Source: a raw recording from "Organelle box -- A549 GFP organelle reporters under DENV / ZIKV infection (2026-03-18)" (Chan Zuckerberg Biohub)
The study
Live A549 human lung adenocarcinoma cells, each well carrying one GFP-tagged organelle marker, were imaged in 3D every 6 h on a spinning-disk confocal in four conditions: two uninfected wells, one with Dengue virus and one with Zika virus. The collection allows organelles and cell shape to be compared with and without infection.

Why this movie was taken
It is one uninfected control field (well A2), one of 16 control fields with this marker; fields of one well may overlap and are not independent. Left panel: GFP-tagged TOMM70, a marker for the mitochondrial outer membrane, as a maximum projection that may not span the cells' whole depth, reduced in size and shown with gamma 0.7 and fixed contrast; the brightest parts can saturate. Right panel: label-free phase of the same field, one plane. 0.353 µm per pixel. Only 4 frames, at 0, 6, 12 and 18 h after the first; cells can move, divide or detach unseen between them. No correction for bleaching, drift or focus was added. The field was not chosen for what it shows and may be uneventful.

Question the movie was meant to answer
Without virus, what do the mitochondrial marker and the cells look like over 18 h, and does anything change, as a baseline for the infected wells?

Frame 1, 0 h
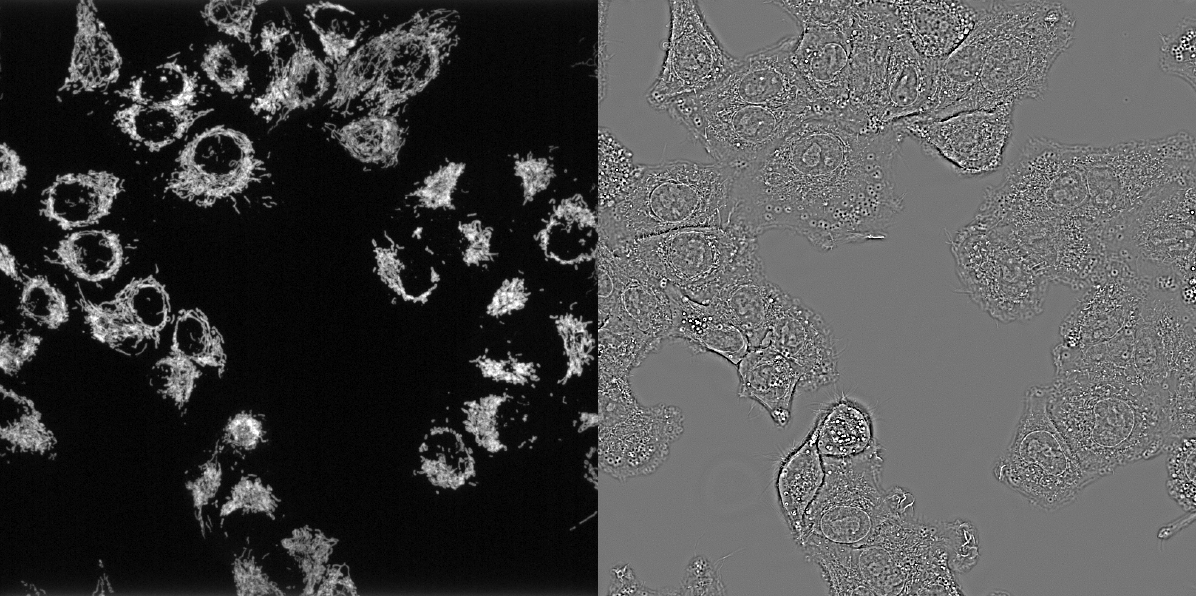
These A549 lung epithelial cells carry GFP on TOMM70, an outer-membrane receptor that takes chaperone-bound precursor proteins, such as metabolite carriers, and passes them to the TOM import pore. The tag therefore outlines mitochondria but does not report their membrane potential or ATP output. Cells normally keep remodelling this network by fusion, fission and transport along microtubules. In other work, TOMM70 also links MAVS antiviral signalling to interferon induction, and flaviviruses alter mitochondrial shape, so this uninfected well shows how much the network varies without virus.

At the start the cells look healthy and attached, forming flat epithelial islands with thin spread margins, clear nuclei and nucleoli, and open substrate between islands. Their mitochondria are mostly separate or overlapping tubules, packed around the nucleus as rings or one-sided caps, while the thin outer cytoplasm holds few; this probably reflects microtubule organisation and the thicker cell centre. The short pieces within the nuclear outlines are probably mitochondria above or below the nucleus, merged by projection. Cells already differ: a few near the upper edge extend long filaments through much of their cytoplasm, while others hold compact masses. One rounded cell at an island's edge has a dense, bright mitochondrial ball; it could be entering mitosis or be poorly attached, and one frame cannot decide.

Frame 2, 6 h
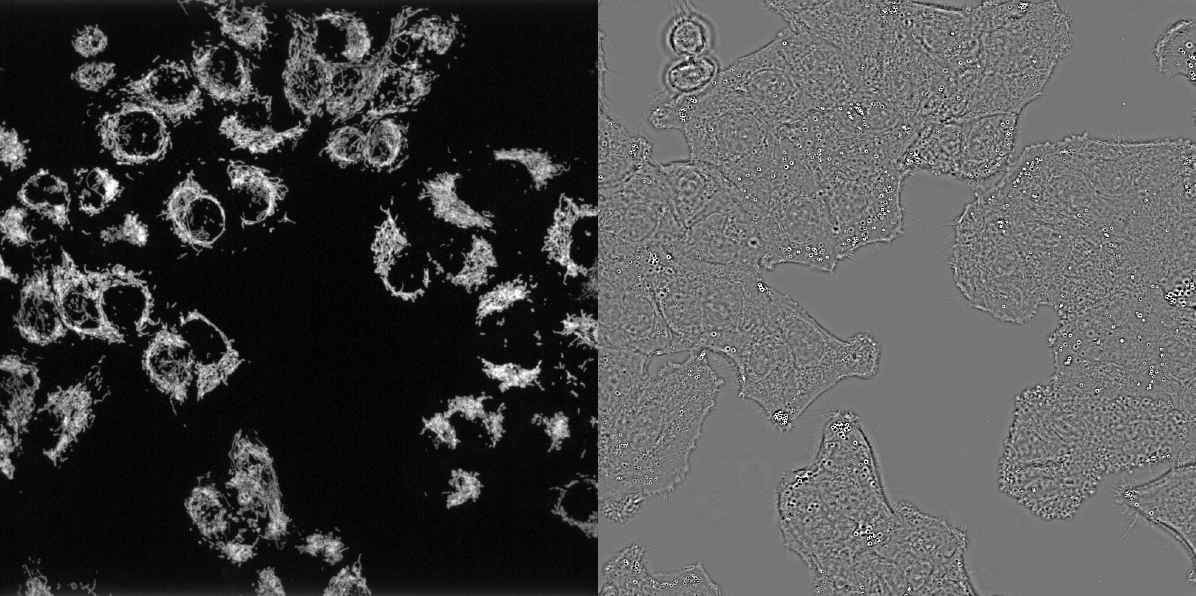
The uninfected cells keep dividing, spreading and migrating, and now cover about 74% of the field, up from 66%. Where a spread cell with long mitochondrial filaments lay at the island's upper-left edge, there are now two touching, rounded cells, each with a compact mitochondrial cluster of similar size (roughly 90 and 100 µm² in projection). They are most likely daughters late in division, though the division itself fell between frames. In other cells, CDK1-driven DRP1 activity fragments mitochondria at mitosis, helping both daughters inherit a share; that would fit the loss of long filaments here, although rounding also crowds the network. A second division is likely at the upper island's right edge, where one thick, raised cell with a single network has given way to two smaller adjoining cells, each with its own nucleus and mitochondrial ring.

The rounded cell of the first frame is gone from the lower island, where a flattened tip with elongated mitochondria now occupies roughly its place. Refractile vesicles filled the rounded cell and now pack this tip, which favours respreading of the same cell, perhaps after dividing, over detachment and replacement.

Elsewhere the islands' margins have advanced: the upper island just touches the right-hand one, and an edge cell extends a broad protrusion into open substrate. Mitochondria remain tubular and perinuclear, with no general fragmentation or signal loss. Nuclei look fainter in phase, probably from a focal-plane change.

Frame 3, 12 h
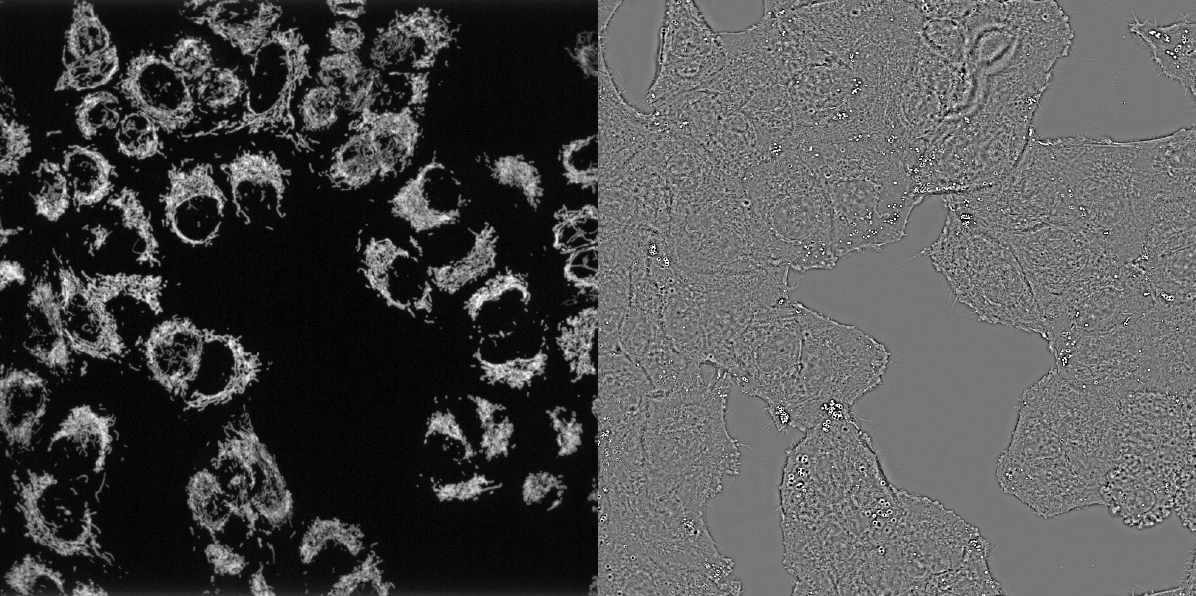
The two rounded cells at the upper-left edge have flattened, supporting the view that they were dividing: their site now holds a tapered, closely apposed pair joined to the island, with two adjoining networks of long mitochondria. Together these networks spread over about 360 µm², against roughly 200 µm² in the rounded pair. This fits the network's regrowth after mitosis, probably through renewed fusion and microtubule attachment, although flattening alone would also spread it out, and the daughters cannot be traced individually.

Cells elsewhere in the upper island have probably divided too. Beside that pair, two sets of small neighbouring mitochondrial rings now lie where larger single rings had been. Farther along, small cells with compact mitochondria occupy an area that held long filaments, and some have thick, refractile borders. Cell movement could explain part of this.

The islands are coming together as their margins spread, and cells now cover about 82% of the field. The narrow contact between the upper and right-hand islands has widened into a seam, and the lower island has reached its neighbour. Mitochondria remain tubular and perinuclear, but in several cells they have shifted around the nucleus, one ring opening into a cap, probably as microtubules and nuclei reposition. Without virus, mitochondrial arrangement therefore varies widely without general collapse.

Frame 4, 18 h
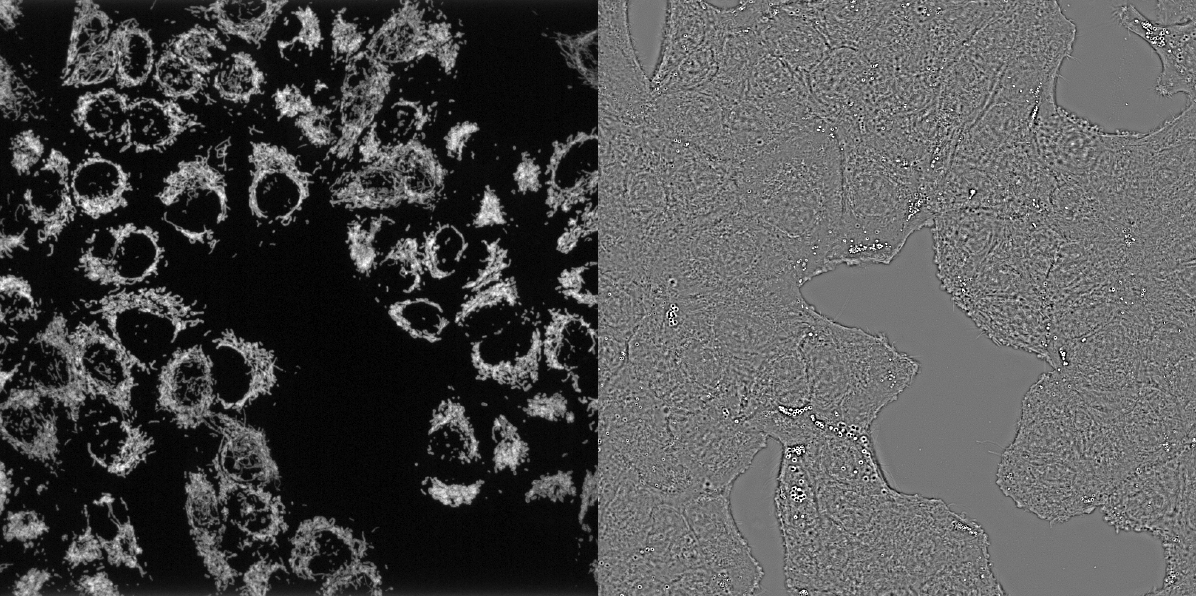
The uninfected cells keep closing their monolayer, now covering about 88% of the field. The lower island, which barely touched its neighbour at 12 h, is now broadly joined to it along a band of refractile vesicles of unknown identity, and the bare strip beside it has shrunk from about 900 to 270 µm² in view. The larger central gap has narrowed less, from about 5,300 to 4,300 µm², mainly where cell margins advanced.

The thick refractile borders in the upper island have disappeared as those cells flattened, and long mitochondrial filaments run through part of that area again; this fits respreading after division without proving it. The bumpy, raised cell at the lower right island's edge has largely smoothed, though its free margin is still beaded, while a new granular, raised cell borders the upper-right gap. No cell is clearly rounded for mitosis in this frame.

The adjoining pair at the left island's free edge keeps its one ring and one cap, so this arrangement can last six hours, while neighbouring cells have rearranged theirs. Mitochondria remain tubular and perinuclear, without general fragmentation, collapse or clear marker loss. The baseline is therefore a growing, filling monolayer with varied mitochondrial layouts, so an infected cell's ring or cap alone would not indicate viral damage.

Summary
TOMM70 marks the mitochondrial outer membrane, so its GFP tag shows where mitochondria lie in these A549 cells, not how well they respire. At 0 h the cells form epithelial islands with thin margins, and most gather tubular mitochondria around the nucleus as rings or caps, probably along microtubules.

By 6 h two touching, rounded cells with compact mitochondria occupy the upper-left edge, where a spread cell with long filaments had been; they are probably daughters of a division missed between frames. By 12 h a flattened pair with long mitochondria fills that site, which fits respreading and network regrowth. Other cells probably divided unseen as well: a raised edge cell gave way to two by 6 h, and sets of small paired networks replaced larger ones by 12 h.

Meanwhile the islands advance into open substrate, and cell cover rises from about 66% to 88% of the field. The upper and right-hand islands touch at 6 h, the lower island reaches its neighbour at 12 h, and broad junctions remain at 18 h around shrinking gaps. Growth, spreading and migration probably all contribute. Mitochondria shift around nuclei throughout, but the population keeps its tubular, perinuclear organisation, showing local remodelling without general collapse.

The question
The movie answers largely for this field. Uninfected cells retain tubular, perinuclear mitochondria without widespread fragmentation, and marker signal per unit cell area varies by only about 10%, with no decline. Mitochondria do cover more of the cell area in projection (about 27% to 33%) as the monolayer fills. Cell shape and coverage change: rounded cells at 0 and 6 h later flatten or are replaced, while islands join from 6 h on. Three other control fields, from both wells, likewise gain cover, keep tubular networks and lose no marker, so these trends are not peculiar to this field. By contrast, many cells in one Zika-infected field hold short, granular mitochondria at 18 h, which is not seen broadly here; one field cannot establish a viral effect. Projection limits any verdict on fine network structure (saturation is negligible), and six-hour gaps hide fusion, fission and most divisions.

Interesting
1. Neighbouring cells organise mitochondria differently, and the left island's free-edge pair keeps one ring and one cap from 12 to 18 h. Centrosome position or migration polarity may set this. The layouts are clear, the cause is speculative. Labelling microtubules and centrosomes, then briefly depolymerising microtubules, would test it.

2. Some upper-edge cells at 0 h have unusually long filaments. In other cells, mitochondria hyperfuse near G1/S (PMC4441460), but the filamentous cell at the upper-left edge had probably divided by 6 h, so it was more likely in late S or G2, and its probable daughters hold long filaments by 12 h. Spreading or cell thickness may matter more than a G1/S stage. I am moderately sure of the difference, unsure of the cause. A FUCCI reporter with 3D network measurements and frequent imaging would help.

3. Refractile vesicles lie along the lower island junction at 18 h. They filled a rounded cell there at 0 h, occupied the island's tip at 6–12 h, and also packed the facing corner of its neighbour before the two met. They might be lipid droplets, lysosomes or lamellar-body-like organelles, carried there or concentrated as the cells met. Their location is clear, their identity unknown. Lipid and lysosome dyes, with faster imaging, could distinguish these possibilities.

